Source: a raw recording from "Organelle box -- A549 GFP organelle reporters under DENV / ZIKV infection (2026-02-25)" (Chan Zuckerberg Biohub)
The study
Live A549 human lung adenocarcinoma cells, each well carrying one GFP-tagged organelle marker, were imaged in 3D on a spinning-disk confocal every 6 h in two uninfected wells, a Dengue-virus well and a Zika-virus well.

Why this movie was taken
It is one field of many in a systematic collection of markers and conditions, not chosen for what it shows, and may be uneventful. It comes from Zika well D2 (9 fields with this marker; fields may overlap and are not independent replicates). Left: GFP-tagged MAP1LC3B, a marker for autophagosomes, as a maximum projection that may not span the cells' whole depth; gamma 0.7, fixed contrast, brightest parts can saturate. Right: label-free phase reconstructed from brightfield, one plane. Four frames at 0, 6, 12 and 18 h after the first; filming began a few hours after virus was added, exact delay and dose not given. 0.352 µm per pixel. No channel reports which cells are infected. Cells can move, divide or detach unseen between frames; bleaching, drift and focus are uncorrected.

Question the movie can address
Do the distribution and brightness of GFP-MAP1LC3B, and the shape and number of the cells, change or stay the same over 18 h in a Zika-virus-treated well?

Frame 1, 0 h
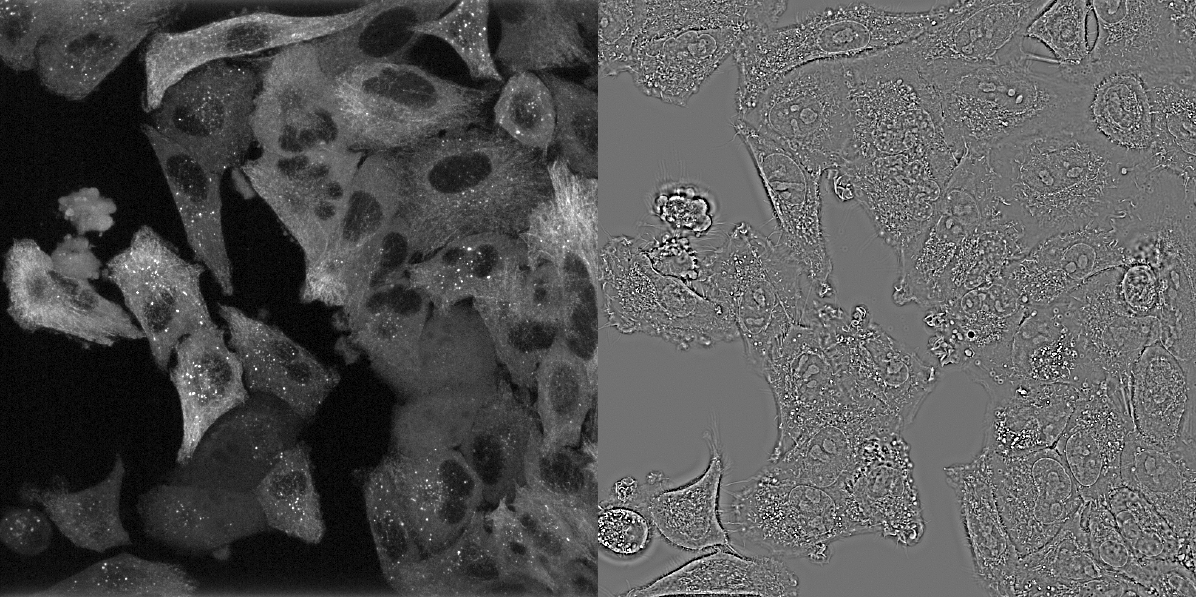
These A549 lung epithelial cells carry GFP on MAP1LC3B (LC3B), a protein that normally cycles between a soluble cytosolic pool and a lipid-linked form on autophagosome membranes. Autophagosomes enclose cytoplasm and fuse with lysosomes, where the cargo is degraded and GFP is dimmed by acid, so puncta reflect the balance between formation and clearance, not flux. Zika virus replicates on remodelled ER; in other work it raised LC3 lipidation with complete flux in endothelial cells [PMC5977252] but impaired flux in eye trabecular cells [PMC12502531]. The movie asks whether LC3B and the cells change over 18 h, though nothing here marks which cells are infected.

At this point most cells look intact, spread and adherent; they cover about three-quarters of the field, with broad open gaps around looser cells on the left. Most LC3B is diffuse in the cytoplasm and weaker in nuclei. Several cells show a fine fibrous texture, probably LC3B associated with microtubules, as its full name suggests. Autophagosome-like puncta are numerous in some cells, often around the nucleus, and sparse in their neighbours. Expression level alone does not explain this: two smooth cells right of the gap have more diffuse GFP than a puncta-rich cell above them. Closely packed or lobed nuclei are plainest in the central region, perhaps in a multinucleated cell, but some lie elsewhere. Two shrunken, blebbed bodies with diffuse GFP are probably dying cells, but this early their death cannot be assigned to Zika.

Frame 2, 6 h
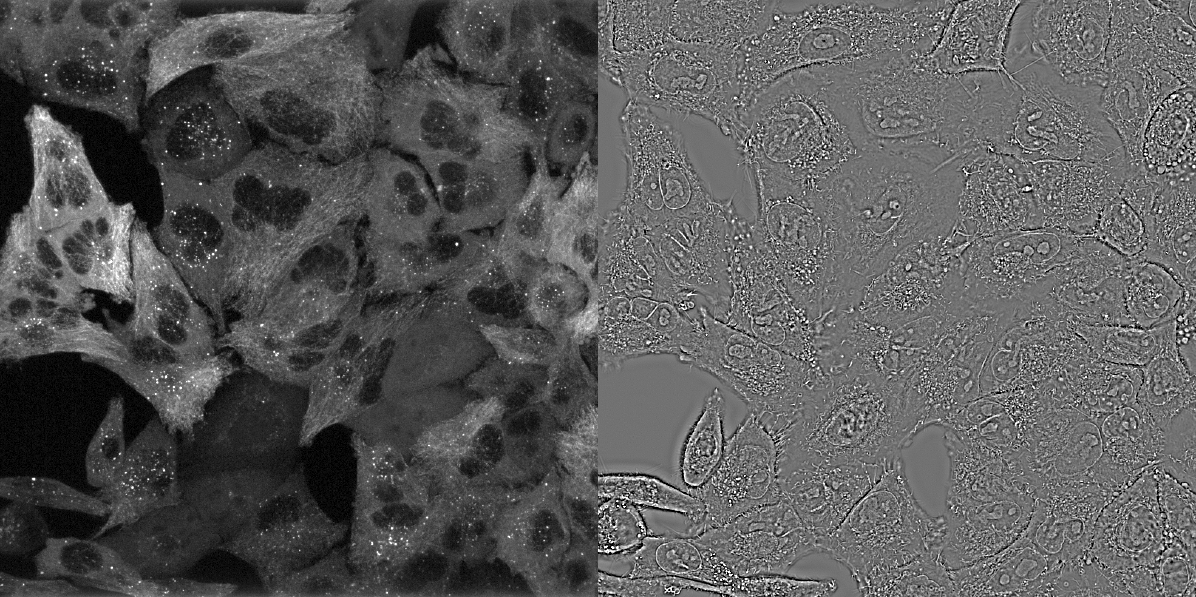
Over these 6 h the surviving cells spread and migrate, making the epithelial sheet more continuous: covered area rises from about 77% to 92% of the field as they close the central channel and narrow the lower gap. Division may have contributed, but none was caught. Uninfected wells fill their gaps too, so this is ordinary A549 growth and spreading. The two blebbed bodies are gone except perhaps for a small blebbed remnant in the gap among the left-hand cells, probably because they detached or broke up. In phase, most cells stay flat and adherent, so there is no widespread cell death here.

LC3B remains largely diffuse and fibrous, and the diffuse pool is as bright as before. Some cells now have conspicuous puncta gathered around or projected over the nucleus, where autophagosomes often meet lysosomes. More formation or slower clearance could produce this, and movement between frames prevents a reliable cell-by-cell comparison.

Deeply lobed or clustered LC3B-poor compartments, probably nuclei, are now plain in several cells, including bright ones on the left, with fibrous LC3B signal running between lobes in some. Lobed nuclei also occur in the uninfected wells of this experiment, so the shape alone does not signal infection; abnormal division in this cancer line is a simpler explanation. In other work, Zika replication vesicles gather on one side of the nucleus in A549 cells [PMC13288479], which could add to it.

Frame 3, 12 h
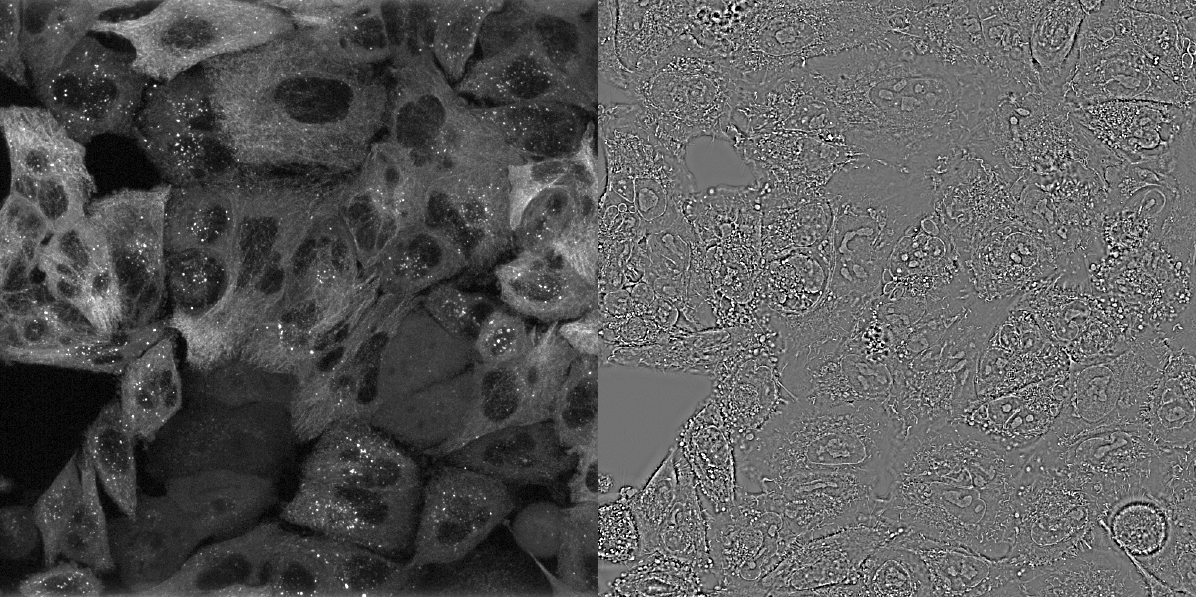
The sheet keeps remodelling without visible collapse: cells have spread into the small lower gap and narrowed the upper-left one, while the brighter cluster beside it has rearranged, so most cells still adhere and move. One cell near the lower edge is now round, with diffuse, dim LC3B and thin processes. It could be rounding for division or detaching to die; a single frame cannot say.

Autophagosome-like puncta remain concentrated near or over nuclei in many cells, at a similar number per cell area as before. The diffuse LC3B pool behind them has dimmed by about an eighth, so puncta stand out slightly more; bleaching, thinner cells or loss of the soluble form could each contribute. A few smooth cells still show almost none, although puncta-rich cells nearby are no brighter, so low expression is not the whole reason.

Several nuclei remain lobed, and some curve around a rounder zone that holds phase granules, weak diffuse LC3B and puncta. Elsewhere, Zika gathers remodelled ER and replication vesicles beside the nucleus in A549 cells [PMC13288479], which could produce this, but infection is unmarked. Phase shows coarse granules or vesicles clustered in a few cells, perhaps enlarged endolysosomes, lipid droplets or early stress; most lack matching bright LC3B.

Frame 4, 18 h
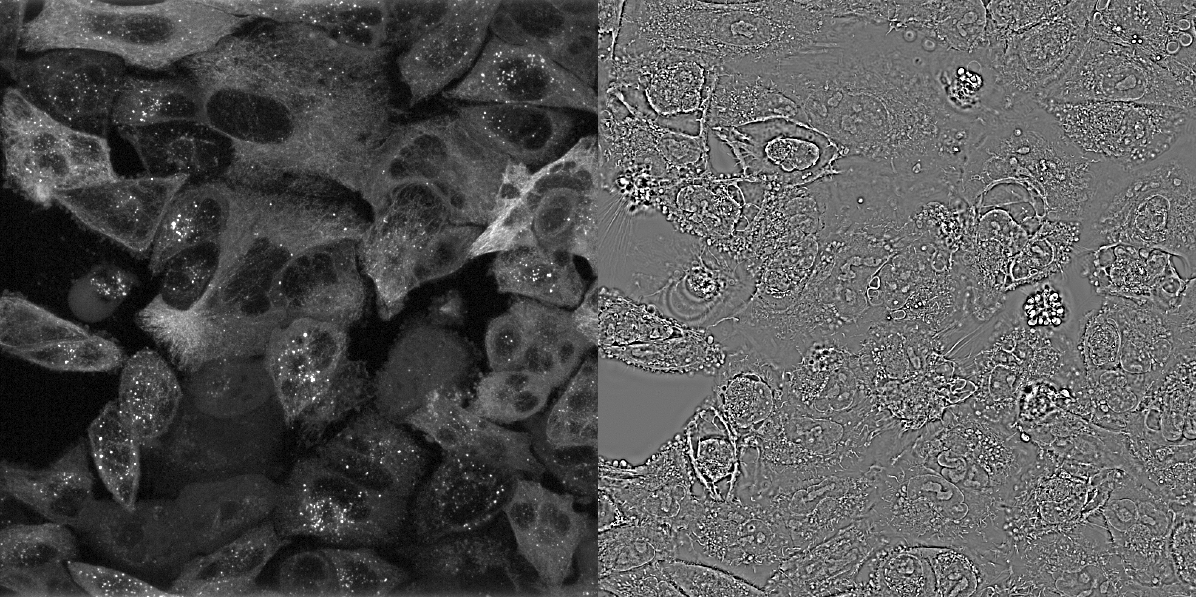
The epithelial sheet now loses cohesion, reversing the earlier spreading: covered area falls from about 95% to 90%. Cells along the left edge have retracted, the bright cluster there has broken into separate angular or spindle-shaped cells, and new gaps open centrally, although cells nearly close the small upper-left hole. In phase several cells have pulled in around their nuclei behind thick, folded borders, and compact, blebbed bodies are probably dying cells. In the left gap, one rounded cell has a smooth swelling filled with diffuse LC3B, while its puncta stay crowded at the other side; soluble LC3B has probably entered a large bleb that excludes organelles.

LC3B shifts modestly from the diffuse pool toward puncta. Diffuse signal drops by about another eighth, while puncta per cell area hold steady and the brightest become about half again as common, in tight perinuclear clusters in some cells. More lipidation or slower lysosomal clearance would do this; loss of soluble LC3B would raise contrast but not brighten puncta. Many attached cells keep fibrous LC3B and lobed nuclei, and a few smooth cells still lack puncta.

Zika cytopathic effect could explain the retraction and death. Crowding remains possible, but imaging stress is less likely, because uninfected fields filmed the same way keep filling their gaps. The 12 h round cell is no longer recognisable, leaving its fate unresolved.

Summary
LC3B cycles between a soluble cytosolic pool and a lipid-linked form on autophagosomes, which deliver cargo to lysosomes. Puncta therefore report the balance between formation and clearance, not flux. At 0 h, most A549 cells were spread and adherent, with diffuse or fibrous LC3B (probably microtubule-associated) and puncta that varied greatly between cells; two blebbed bodies were probably dying. By 6 h, cells had spread and closed the central channel, some had conspicuous perinuclear puncta, and lobed nuclei were plain in several. At 12 h, the sheet was still filling gaps, the diffuse LC3B had begun to dim, some nuclei curved around rounder granular zones, and one cell had rounded up. By 18 h, cells had retracted and separated, gaps had opened, and blebbed, probably dying bodies had appeared, while the diffuse pool dimmed further and the brightest puncta became more common. Late Zika cytopathic effect is plausible, but infection is unmarked.

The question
Yes, in part. LC3B distribution shifts modestly: the diffuse pool falls by about a quarter over 18 h, puncta per cell area stay about constant (near 16 per 1000 µm²), and the brightest puncta rise by roughly 60%, so the share of signal in puncta grows from about 4% to 6.5%. Two other fields of this well lose a similar amount of diffuse signal and gain brightest puncta, though one barely gains puncta share. Three uninfected fields lose only 7–15% of diffuse signal and gain no puncta share, so bleaching alone is an unlikely cause. Cell shape changes clearly: covered area rises from 77% to 95% by 12 h, then falls to 90% with retraction, rounding and blebbing. The uninfected fields keep filling their gaps to 18 h without such retraction. Cell number was not counted, because nuclei overlap; mass loss did not occur, but modest gain or loss cannot be excluded. The contrast with uninfected wells fits a Zika effect, but it rests on one Zika well with no infection marker. In other work, wild-type A549 cells given low doses stayed confluent for 6 days [PMC7349056], so the unknown dose matters.

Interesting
First, many nuclei are lobed or clustered, and some curve around a rounder granular zone. Lobed nuclei also occur in the uninfected wells, so failed division in this cancer line probably explains many. The rounder zones might still be viral: Zika replication vesicles gather on one side of the nucleus in A549 cells [PMC13288479]. The shapes are clear; the cause is uncertain. Staining for DNA, lamin, viral envelope and double-stranded RNA would separate these.

Second, two neighbouring cells stay smooth and almost free of puncta, at least through 12 h, although their diffuse GFP matches or exceeds that of puncta-rich neighbours. Their GFP also fills the nucleus evenly and shows no fibres. Low expression therefore does not explain them; perhaps their GFP is cleaved from LC3B or cannot be lipidated. I am fairly sure of the pattern, not the cause. Endogenous LC3 staining, with and without bafilomycin, would test it.

Third, puncta brighten while the diffuse pool dims. More lipidation or blocked clearance would both do this, and other work finds complete Zika-driven flux in endothelial cells [PMC5977252] but impaired flux in trabecular cells [PMC12502531]. I am moderately sure of the shift. A tandem acid-sensitive LC3 reporter with a viral stain would tell them apart.

